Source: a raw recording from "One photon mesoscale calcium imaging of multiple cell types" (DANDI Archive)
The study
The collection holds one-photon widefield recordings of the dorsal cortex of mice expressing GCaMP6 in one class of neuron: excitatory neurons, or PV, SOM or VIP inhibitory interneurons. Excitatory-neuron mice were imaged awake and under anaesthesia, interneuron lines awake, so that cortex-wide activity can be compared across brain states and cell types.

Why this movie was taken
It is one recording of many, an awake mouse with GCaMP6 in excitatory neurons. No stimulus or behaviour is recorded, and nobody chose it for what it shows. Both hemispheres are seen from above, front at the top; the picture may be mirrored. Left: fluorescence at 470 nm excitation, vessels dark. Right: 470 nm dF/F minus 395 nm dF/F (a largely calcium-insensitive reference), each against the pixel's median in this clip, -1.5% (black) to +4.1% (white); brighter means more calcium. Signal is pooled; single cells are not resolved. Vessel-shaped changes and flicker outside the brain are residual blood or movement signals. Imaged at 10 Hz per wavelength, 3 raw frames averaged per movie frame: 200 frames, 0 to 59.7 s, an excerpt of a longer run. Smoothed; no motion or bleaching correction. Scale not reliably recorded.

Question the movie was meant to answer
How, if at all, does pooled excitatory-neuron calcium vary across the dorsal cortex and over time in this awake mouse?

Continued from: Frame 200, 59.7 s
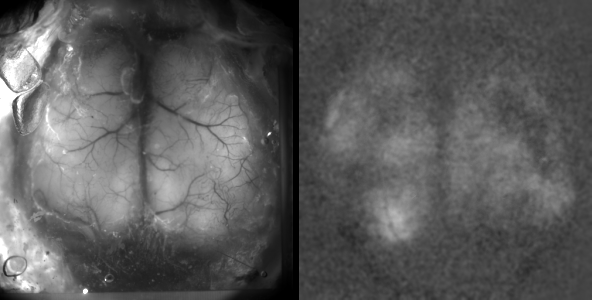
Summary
Excitatory neurons across the dorsal cortex move among a few recurring patterns. Shared thalamic, callosal and neuromodulatory drive probably pairs the hemispheres, most tightly in anterolateral, central and retrosplenial cortex (left-right correlations 0.96, 0.89 and 0.94) and less in lateral and probable visual cortex (0.48 and 0.49), where local input makes the sides differ. Anterolateral areas are active in front of suppressed lateral cortex at 5.1, 8.1, 31.2 and 39.9 s, and this reverses at 11.1 and 32.4 s. Over the minute they are not a see-saw: their simultaneous correlation is near zero. Medial cortex opposes them at 15.6, 48.0 and 51.6 s but joins them at 33.0 and 44.7 s. Two central-parietal surges, peaking near 27.9 and 41.7 s, dominate the minute. Each rises out of a widespread withdrawal, leaves posteromedial cortex most active, and is followed by anterolateral activity and a probable blood-flow response. Withdrawn drive or inhibition could produce the lulls, but inhibitory cells are unlabelled.

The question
The movie answers descriptively but only partly. Pooled excitatory calcium varies strongly by area and within 0.3 to 1 s, both above and below each area's median. The unequal lulls at 0 s, the one-sided posterior bursts at 26.1 and 59.7 s, and the paired anterolateral pattern at 39.9 s show regional and hemispheric differences. The 27.9 and 41.7 s surges show broad coordination. The surges and many lulls also appear in uncorrected fluorescence, which favours calcium. Some readings depend on the blood correction: the second central rise at 42.6 s and the visual lows at 44.1-45.9 s are not matched by uncorrected changes, and lateral lulls after bursts are deeper without correction. Similar paired anterolateral and lateral patterns appear in two other awake mice of the collection. Causes, cell-level firing and exact area borders remain unknown without behaviour, single-cell resolution or a functional map.

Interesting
1. After each surge, uncorrected fluorescence over central cortex falls about 2 to 3% below its median roughly 1.2 to 1.5 s after the peak, along a dark branching vessel tree, and recovers within about 1 to 1.5 s. This looks like a blood-flow response, and anterolateral activity appears alongside it. I am confident of the timing, but two events are few. Body and face video and separate haemoglobin imaging would test whether movement drives both.

2. Lateral activity in the usual deeper-dip hemisphere tends to precede paired anterolateral activity by about 1.5 s (correlation 0.38 outside the surges, above chance, and similar in three parts of the clip), as from 6.9 to 8.1-8.4 s and 56.1 to 57.3 s. A cortical route or a repeated movement could explain it. Longer recordings, face video and silencing of the lateral site would test it.

3. One probable visual site bursts without a matching partner at 26.1 s and is active again at 37.2 and 47.7 s; at 59.7 s a more medial posterior site bursts in the other hemisphere. In other mice, ongoing activity is less bilateral in monocular visual cortex [PMC6510533]. Retinotopic mapping, eye tracking and recordings in darkness would help.

4. Retrosplenial cortex pulses about every 0.6 s from 48.0 to 50.4 s. This is near the sampling limit, so a faster rhythm may be disguised; faster imaging with breathing and whisker records would test it.

